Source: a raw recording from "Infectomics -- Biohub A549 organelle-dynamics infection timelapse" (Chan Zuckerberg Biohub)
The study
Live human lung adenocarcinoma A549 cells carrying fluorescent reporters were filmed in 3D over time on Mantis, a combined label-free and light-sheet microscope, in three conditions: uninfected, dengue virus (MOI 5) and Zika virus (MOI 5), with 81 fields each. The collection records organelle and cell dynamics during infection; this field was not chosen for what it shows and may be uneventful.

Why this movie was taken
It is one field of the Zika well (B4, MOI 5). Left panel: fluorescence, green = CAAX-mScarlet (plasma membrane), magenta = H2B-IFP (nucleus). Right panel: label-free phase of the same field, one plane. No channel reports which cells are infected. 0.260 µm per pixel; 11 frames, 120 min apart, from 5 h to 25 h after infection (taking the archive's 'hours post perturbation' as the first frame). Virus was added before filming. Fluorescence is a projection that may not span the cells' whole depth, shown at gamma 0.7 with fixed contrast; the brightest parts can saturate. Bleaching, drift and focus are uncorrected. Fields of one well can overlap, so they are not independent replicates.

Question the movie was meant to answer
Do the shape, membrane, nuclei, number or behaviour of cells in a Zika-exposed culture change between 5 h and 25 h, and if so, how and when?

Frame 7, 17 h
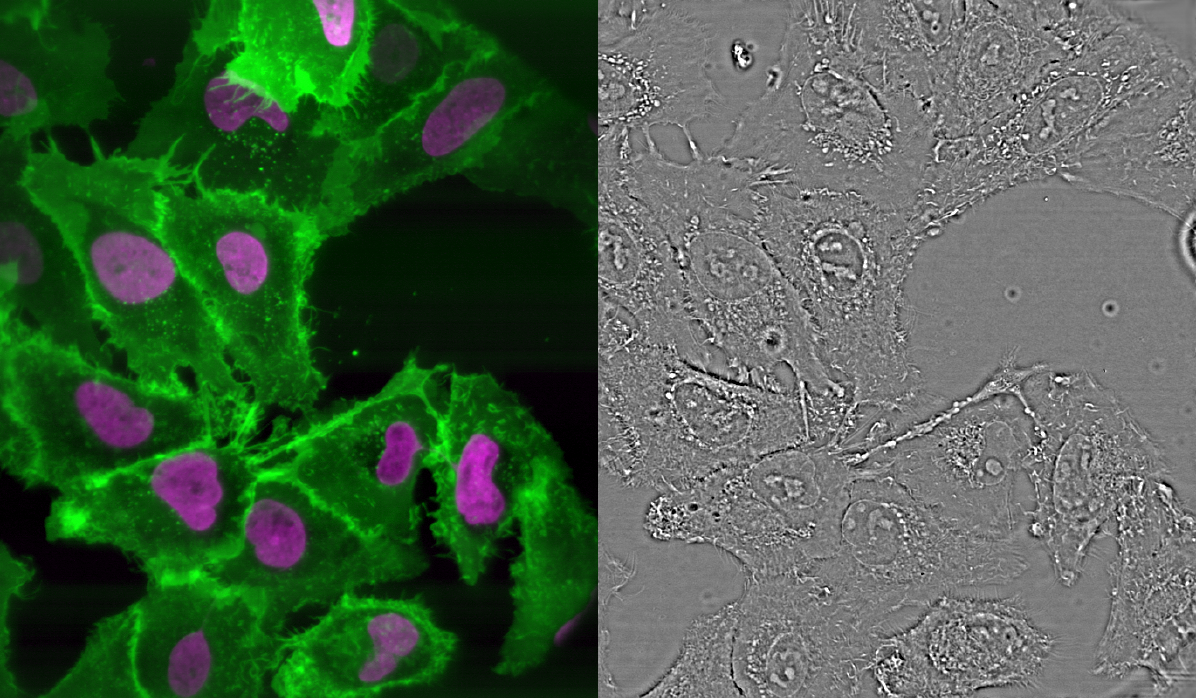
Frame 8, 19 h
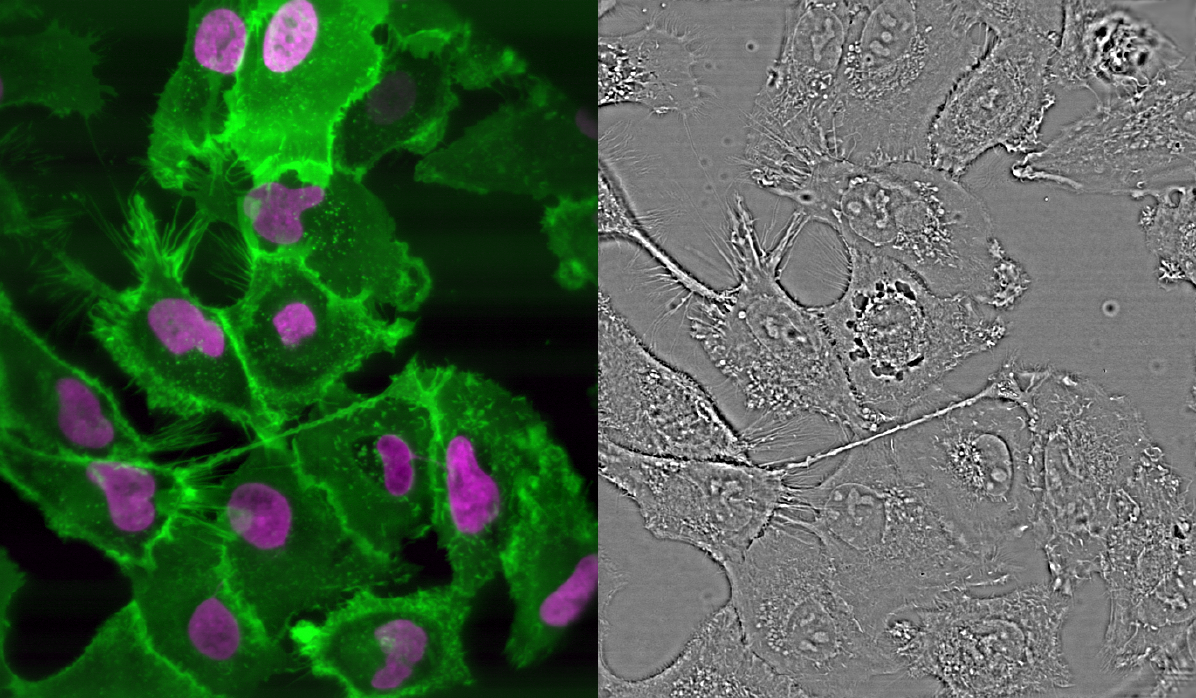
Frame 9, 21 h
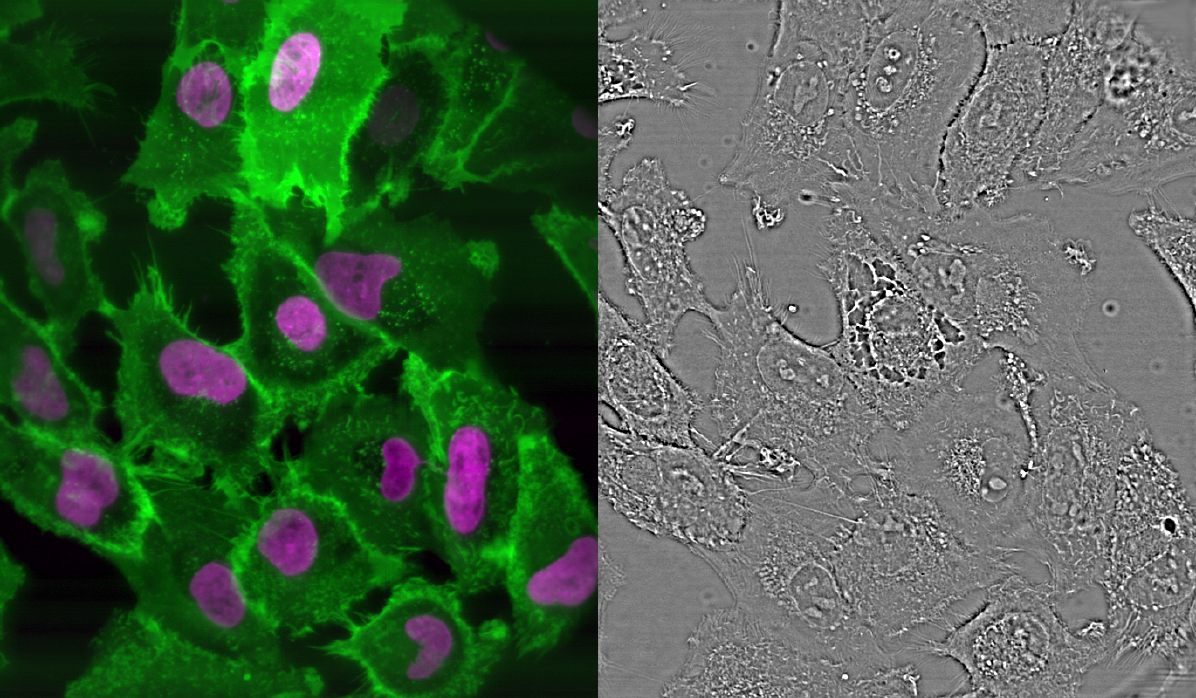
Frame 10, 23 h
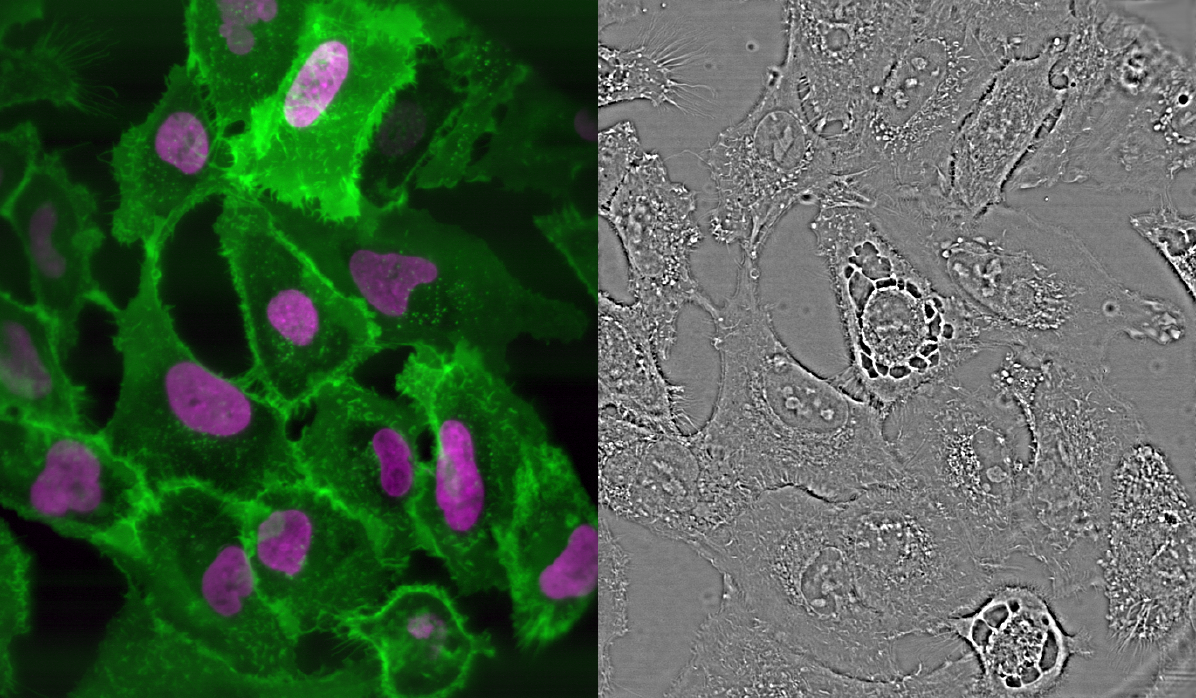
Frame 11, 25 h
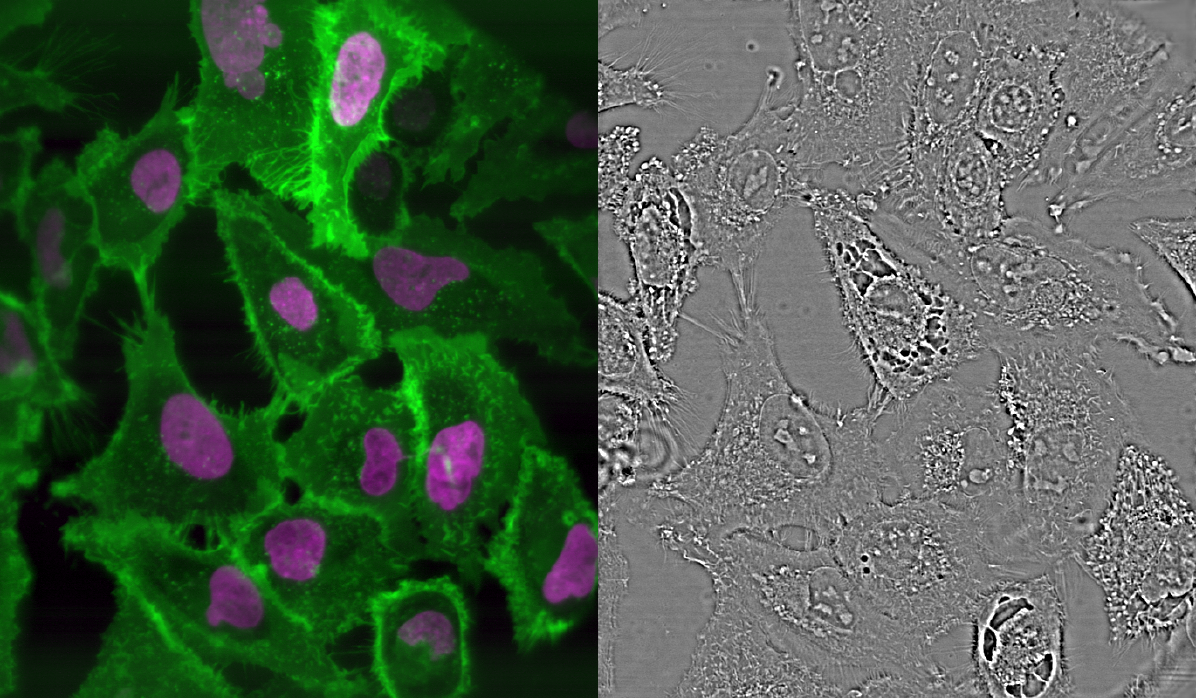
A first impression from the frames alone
Staged perinuclear vacuolation that seems to partly collapse by 25 h. Seen: this cell can be followed from 5 h and shows no vacuole ring before 19 h. Dark bodies then ring the nucleus, become angular clefts at 21 h, rounded compartments at 23 h, and irregular clefts reaching toward the cell tip at 25 h. The nucleus stays uncondensed and CAAX rims are not evident. Known: Zika can cause ER-derived, paraptosis-like vacuoles (PMC6971992). Inference: this is dilating ER. The loss of rounded form at 25 h may mean the compartments drain, collapse or fuse, so the process may not run one way. The cause is unproven, and a shift of the single phase plane could mimic the last step.

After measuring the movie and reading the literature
Vacuoles ring one Zika-exposed cell; collapse unproven
In a culture exposed to Zika virus, one lung cell that looked ordinary until 17 h formed a ring of fluid-like compartments by 19 h that grew until 23 h and looked smaller and less rounded at 25 h, but a single optical plane cannot show whether they really collapsed.

First, what could not be tested: the compartments' volume needs the phase stack, their identity needs an ER marker, and their cause needs an infection marker. None is in these movies.

What is seen is late vacuolation in one well-followed cell. Its cytoplasm is ordinary until 17 h. By 19 h dark, bright-walled compartments surround its centre, and they grow to 23 h. Closed area is 19, 69, 142 and 158 um2 at 17, 19, 21 and 23 h, and growth holds in six of six settings. The nucleus is not apoptotic; its dip in area at 19 h coincides with a dip in total H2B signal and may come from the projection. CAAX rims are absent, which is weak evidence in a projection.

At 25 h the compartments are smaller in this plane. Area, median size and solidity fall in six of six settings, form factor and number in five of six. Against collapse, dark area is flat, walls persist and the area drop ranges from 16 to 59% with threshold. The shrinkage is measured in one cell over one interval. A second cell with two vacuolated frames keeps large compartments by eye. A static dust mark argues against gross defocus, but a small shift or a change in cell height would also produce this, because the phase image is a single-plane excerpt. The staged change from angular to rounded is mixed: solidity agrees in five of six settings, form factor in four.

The ring encloses the nucleus together with an adjoining granular body in two of three vacuolated cells; the body is visible beforehand in one of two. In A549 cells Zika replication vesicles cluster beside the nucleus within cytoskeletal cages. Equating the two is inference. In the dengue cell the foam abuts the nucleus, so the arrangement is not general.

Vacuolation is seen in three cells here, in one partial cell in one of two other Zika fields, in dengue in a foamier form, and in neither mock field at the times viewed. One mock frame at 13 h gave a detector peak and was not viewed. With one well per condition, neither a viral cause nor Zika specificity is shown.

ER-derived vacuolation in Zika-infected cells is established; the primary report was inaccessible, and the record has no paper. The likely reading is a known cytopathic effect. What remains new is the geometry in two cells and a late shrinkage whose nature is untested.

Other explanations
1. True drainage, collapse or fusion at 25 h, 0.25. For: area, median size and solidity fall in 6 of 6 settings. Against: dark area flat, walls persist, 1 cell, one interval, one plane.
2. Plane shift or change of cell height, 0.4. For: one plane, drop of 16 to 59% depending on wall contrast. Against: no gross defocus of dust or neighbours; the vertical position of this cell was not measurable.
3. Compression by a narrowing cell, 0.25. For: the outline looks narrower at 25 h by eye. Against: width not measured.
4. Endosomal or plasma-membrane vacuoles (macropinosomes), about 0.2 for the organelle. For: large, dark, fluid-like. Against: no CAAX rims, but absence in a projection is weak evidence.
5. Non-viral stress or a well effect, about 0.2. For: one well per condition; unviewed mock detector peak. Against: none seen in 2 mock fields at six times.
6. Lipid droplets, under 0.05. For: the dengue cell is foamy. Against: here compartments are dark, the low-index contrast if bright means dense (sign inferred).

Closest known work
Nearest opened for the vacuoles: PMC6971992 (passages), a review stating that time-lapse and electron microscopy showed extensive ER-derived vacuoles in Zika-infected cells ending in paraptosis-like death. Same: vacuolation over time, non-apoptotic. Differs: no label-free A549 sequence described there.
Nearest opened for the geometry: PMC13288479 (passages), A549 cells in which Zika replication vesicles cluster beside the nucleus, with a vimentin cage around the cluster and a microtubule cage around cluster plus nucleus, assayed by 24 h. Same: cell line, time, enclosed domain. Differs: fixed staining; no vacuole ring in the passages read.
PMC5470047 (Monel et al. 2017, primary report): not opened, not in the open collection. Whether its movies show shrinking vacuoles is unknown.
PMC7508361 (opened): vacuolation in Zika-infected myoblasts. PMC9555206 (opened): vacuoles in neural progenitors, increasing by 72 h. PMC9431523 (opened): Zika damage in A549 by impedance; no vacuoles in passages read. PMC11581322 (abstract only): transient BK polyomavirus vacuoles, different virus.
Left as new: only vacuoles lying outside the nucleus-plus-granular domain (2 of 3 cells) and a possible, untested late shrinkage (1 cell).

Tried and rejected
Whole-field compartment area does not separate conditions: mock 325-723, main Zika 352-1183, other Zika 246-939, dengue 588-1491 um2 per frame; it counts edges and debris. Its local peaks include mock 006002 at 13 h (0.233) and Zika 008005 at 9 h (0.225), frames not viewed, so it cannot certify absence. The circular ROI included cell edges and was replaced by hand-drawn, unblinded ROIs. The 19 h nuclear dip was not accepted as biology. Two retracted cells with crescent nuclei in Zika 006004 lack a vacuole ring and were not counted.

